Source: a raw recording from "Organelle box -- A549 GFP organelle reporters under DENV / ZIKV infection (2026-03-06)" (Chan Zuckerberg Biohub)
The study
Live A549 human lung adenocarcinoma cells, each well carrying one GFP-tagged organelle marker (MAP4, TOMM70, VPS35, ATG101, ATP1B3 or PEX3), were imaged in 3D every 6 h on a spinning-disk confocal, in two uninfected wells, a Dengue-virus well and a Zika-virus well per marker.

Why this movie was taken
It is one uninfected control field (well B4) among 34 ATG101 fields: 17 uninfected (A4, B4), 9 Dengue (C4), 8 Zika (D4). It was not chosen for what it shows and may be uneventful. Left panel: GFP-ATG101, a marker for autophagosome formation sites. Right panel: label-free phase of the same field, one plane, reconstructed from brightfield. Only 4 frames, at 0, 6, 12 and 18 h after the first; cells can move, divide or detach unseen between them. 0.353 µm per pixel. GFP is a maximum projection that may not span the cells' whole depth, reduced in size, gamma 0.7, fixed contrast; the brightest parts can saturate. No bleaching, drift or focus correction was added. Fields of one well may overlap and are not independent replicates.

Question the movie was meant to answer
Without virus, how are the GFP-ATG101 signal and the cells' shape, number and arrangement distributed, and do they change over 18 h?

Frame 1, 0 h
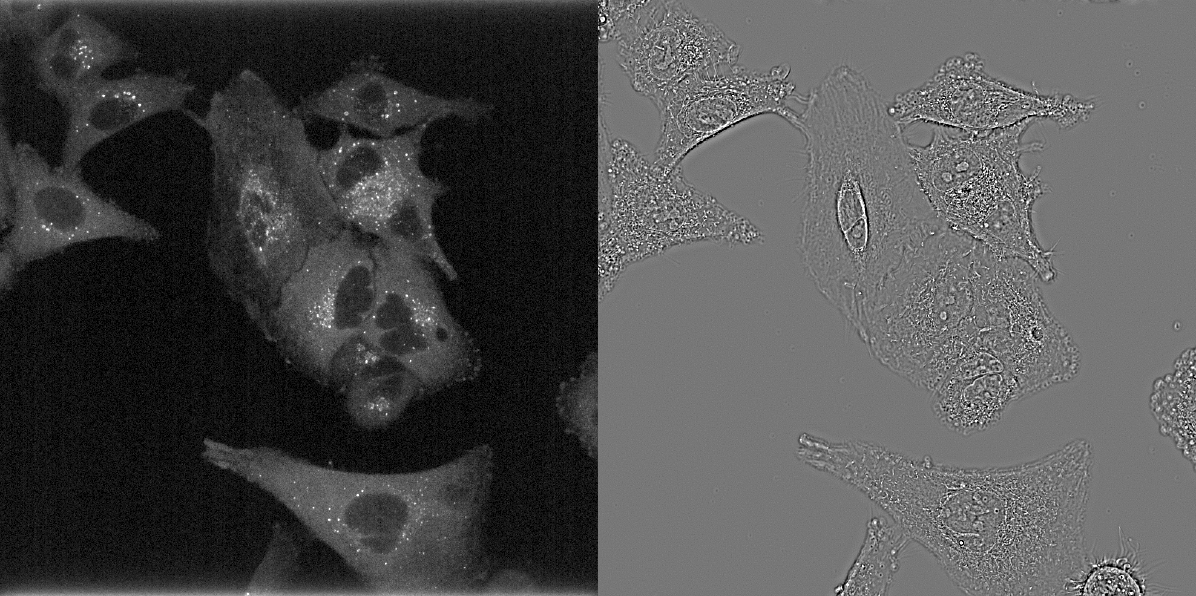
These A549 lung carcinoma cells carry GFP-tagged ATG101, which binds ATG13 in the ULK1 kinase complex with FIP200. From other work, the subunits stay bound together in fed cells while mTORC1 restrains the complex [PMC5869855]; what changes when autophagy starts is location, as it gathers for minutes at ER-associated sites where phagophores form. Six-hour sampling therefore captures standing populations of puncta, not individual assembly events. Dengue and Zika viruses remodel ER membranes and engage autophagy, so this uninfected field helps define the baseline.

At the start, most ATG101 is spread through the cytoplasm and is scarcer in the nuclei, consistent with a complex largely not recruited to membranes. Nearly every well-seen cell also holds puncta, from some 55 small, scattered ones in the large spread cell below the cluster to dense perinuclear groups in several clustered cells. These are probably basal initiation sites, but some could be tag aggregates or autofluorescent lysosomes; one time point cannot measure flux. A large, thinly spread cell has weak cytosolic signal but many juxtanuclear puncta. They surround a sharply outlined oval with a nucleolus-like body and a line across it, so this is probably its nucleus, deeply folded or two-lobed, or two nuclei pressed together.

The culture is sparse: cells share contacts in a central island, while others extend tapered processes into open substrate. One rounded cell at the field's edge keeps fine retraction fibres, suggesting mitosis or detachment.

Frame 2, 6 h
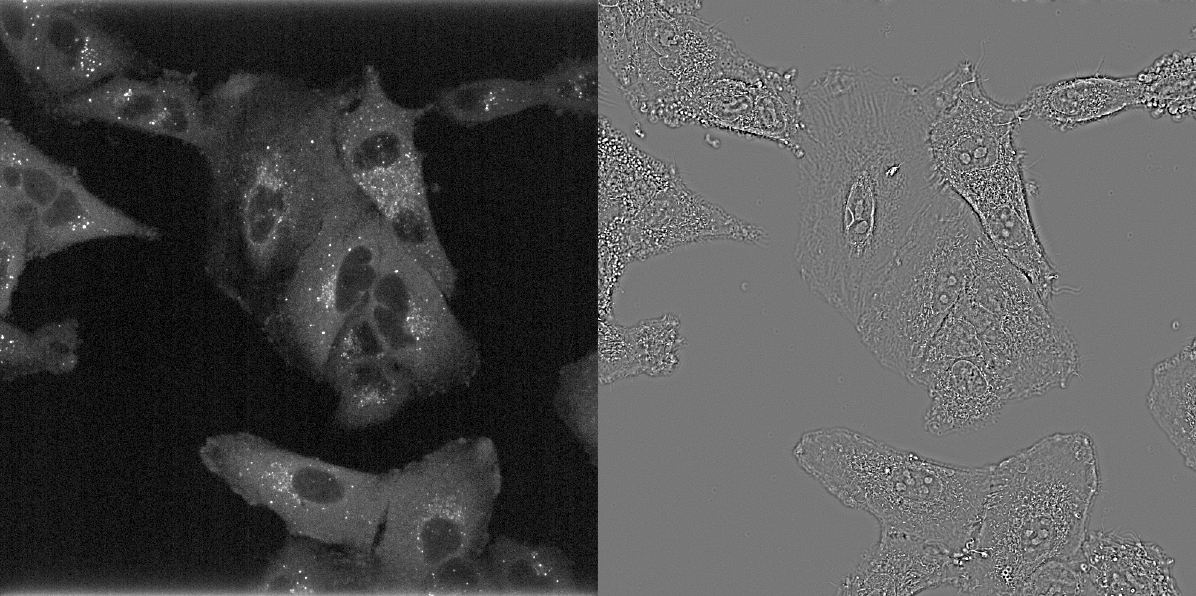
The culture keeps growing and rearranging while ATG101 remains mostly cytosolic, with no field-wide shift into puncta. Two cells have probably divided unseen. The spread cell below the island, with a nucleus of about 280 µm² in projection, is replaced by two adjoining cells with nuclei of about 150 µm² each. The triangular cell to the left of the island, which had one nucleus of about 170 µm², is replaced by two tightly apposed cells with nuclei of about 80–90 µm². In both, the two nuclei share the footprint and roughly the nuclear area of the one before, as expected for daughters; neighbours moving in are the alternative. The lower pair's puncta sit closer to the nuclei than before, and the pair holds more of them (about 85–90 against 55), so the population was kept or rebuilt, perhaps as organelles regrouped after division. The rounded cell at the edge is no longer seen and attached cells lie there, so it may have been mitotic and respread.

The island's upper cell has left its place, and two small cells now lie beyond it, one tapered and one blebbing, possibly its daughters. Its binucleate-looking neighbour, or closely apposed pair, has narrowed and extended into the gap but keeps its dense puncta between the nuclei, so this population persists through the shape change.

The thin cell has spread wider. ATG101-poor nucleoplasm now lies within its phase oval, ringed by puncta and crossed by a few more near the fold, which supports reading the oval as the nucleus.

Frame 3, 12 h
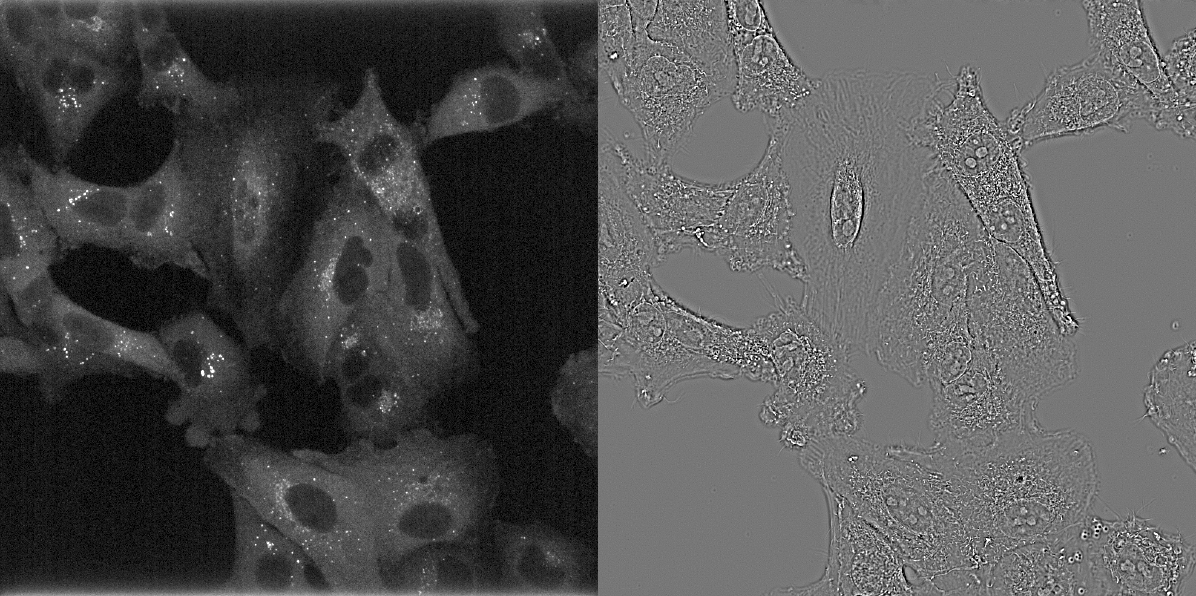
The cells are closing up the open substrate by migrating and spreading, while ATG101 stays mostly cytosolic with scattered and perinuclear puncta. The apposed pair from the left group has advanced to meet the thin cell, and others form a chain reaching toward the lower pair, enclosing two cell-free gaps. The lower pair has spread up against the island. Net growth is hard to judge because cells also enter across the field's edge.

The thin cell still spans its place between the neighbours, but its margin toward the tapered cell has become so thin that ATG101 signal there is barely above background, while the cytoplasm over and around the nucleus stands out as a narrow ridge. The nucleus itself has not slimmed: its phase outline stays about 11–12 µm across, as at 0 and 6 h. The ATG101 ring is less distinct because signal and puncta now project over the nucleus, so thicker cytoplasm above it, or a changed focus, is likelier than squeezing. Aligned phase striations in the thin margin suggest stress fibres pulling it flat.

Puncta vary between neighbours: the blebby cell at the chain's tip holds a few large, very bright bodies, possibly clustered sites, aggregates or lysosomes. The tapered binucleate-looking cell keeps its dense internuclear puncta while its tail lengthens, supporting a stable, cell-specific baseline.

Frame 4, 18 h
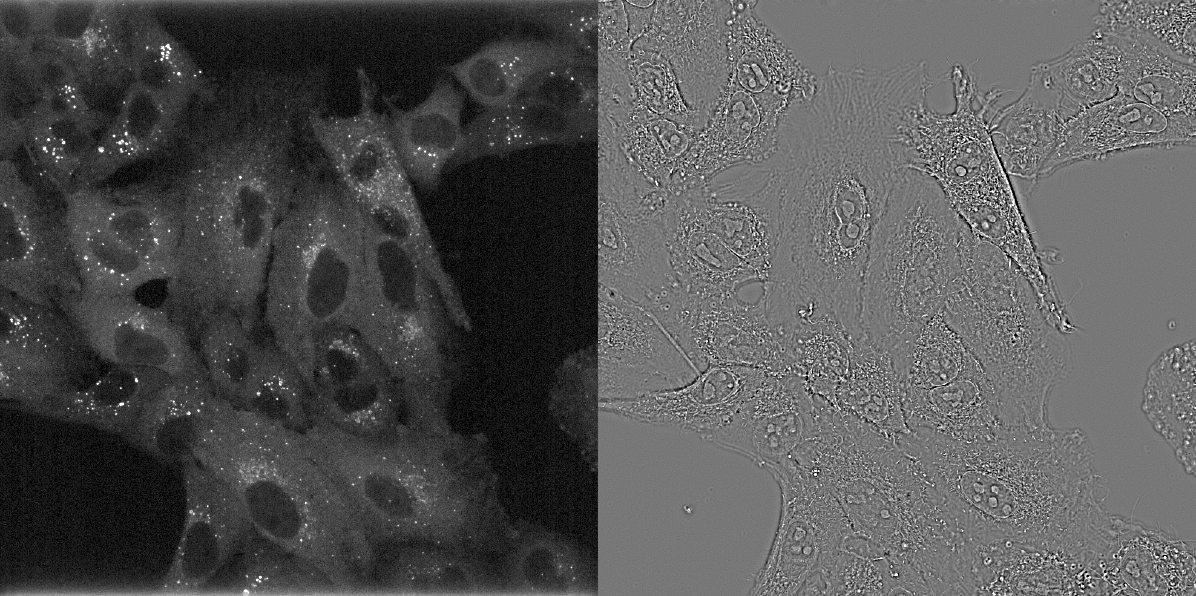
The separate groups have joined into a nearly continuous sheet as cells spread and move in from several sides. Cells from the upper left now occupy much of the upper gap, while the lower gap has shrunk to a small hole. Lamellipodial crawling probably drives this, but six-hour sampling cannot show the mechanism. Open substrate remains farther out.

The thin cell has more cytosolic ATG101 signal on the side toward the left pair, while an island cell now presses against its other side. Its nucleus is again clearly ATG101-poor, with two lobes, each holding a nucleolus, and a cleft between them. The fold is thus a lasting feature of this nucleus, and the blurred ring at 12 h fits overlying cytoplasm or focus better than a change of nuclear shape. In contrast, the lobed nucleus of the island's left cell has become smooth.

The blebby cell is no longer identifiable. Two small cells lie near its former place, one richer in bright puncta; they could be daughters that inherited these bodies unequally, or incoming neighbours.

ATG101 remains mostly cytosolic. Very bright bodies are more prominent in cells at the upper left and lower left, but puncta per cell-covered area are about what they were at 0 h, and the tapered cell keeps its internuclear cluster. Crowding has therefore not visibly triggered uniform recruitment, although autophagic flux remains unmeasured.

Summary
ATG101 binds ATG13 in the ULK1 kinase complex. From other work, this complex is largely cytosolic in fed cells and gathers briefly at ER-associated sites when phagophores form. Throughout this movie, most GFP-ATG101 stayed cytosolic and was scarcer in nuclei, while nearly every well-seen cell also held scattered or perinuclear puncta.

The culture changed more than the marker did. At 0 h, a central island and separate cells left much substrate open. By 6 h, the large cell below the island and the triangular cell to its left had each been replaced by two adjoining cells whose nuclei were about half the size, probably after division, and the rounded edge cell was no longer seen. By 12 h, cells had spread and joined into chains around cell-free gaps. By 18 h, a nearly continuous sheet crossed the field's centre, with open substrate farther out. Division and entry both probably contributed. The thin cell's folded nucleus kept its width from 0 to 12 h, although its ATG101 ring blurred at 12 h. Very bright puncta became prominent on the left side by 18 h, without a field-wide shift.

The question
Largely answered for this field. Without virus, ATG101 is mainly diffuse cytosolic signal plus puncta whose number and brightness differ between neighbours, from scattered to dense perinuclear groups. All four frames show this. Detected puncta number about 25, 24, 20 and 23 per 1000 µm² of cell-covered area at 0, 6, 12 and 18 h, a low estimate because dense clusters merge, and they hold only about 3–4% of the signal. Only the very brightest class rises, from 0.4 to 1.3 per 1000 µm², mostly in left-side cells at 18 h, some of them perhaps incoming. Cell number and coverage clearly increase: covered area goes from about 38% to 71%, and visible nuclei from about 15 to about 30, a rough count by eye that mixes division with entry. Tapered cells around an island become a spread, adjoining sheet. Three other uninfected fields, in the same and the other well, fill in similarly (about 53–57% to 75–81%) with comparable, steady puncta density (19–27 per 1000 µm²). Flux is unmeasured, and four fields do not define the full uninfected range.

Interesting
1. The tapered, binucleate-looking cell keeps dense puncta between its nuclei in all four frames, with no phase border seen between them. They may gather around a shared centrosome–Golgi region. Their persistence is fairly certain; binucleation is likely but unproven, and identity as initiation sites is unknown. Membrane, centrosome, FIP200 and WIPI2 labels would test this.

2. Two island cells have lobed nuclei at 0 h; the right one looks smoother by 12 h and the left one by 18 h, as the cells spread and elongate, while the thin cell's nucleus keeps its fold. In endothelial cells, smooth and wrinkled nuclei have the same volume and surface area, and rounding of the cell wrinkles the lamina [PMC12910434], so spreading or tension could smooth the envelope here, but unseen division or replacement is possible. Confidence is moderate for the shape change, low for cause. Frequent 3D imaging with lamin labelling and myosin inhibition would help.

3. Very large, bright bodies appear in only some cells, including the blebby cell at 12 h and the upper-left cells at 18 h. They could be stalled autophagy sites, tag aggregates or autofluorescent lysosomes. Their uneven occurrence is clear; their identity is unknown. Untagged controls, LAMP1 and p62 staining, and minute-scale imaging with ULK1 or VPS34 inhibition would distinguish these.

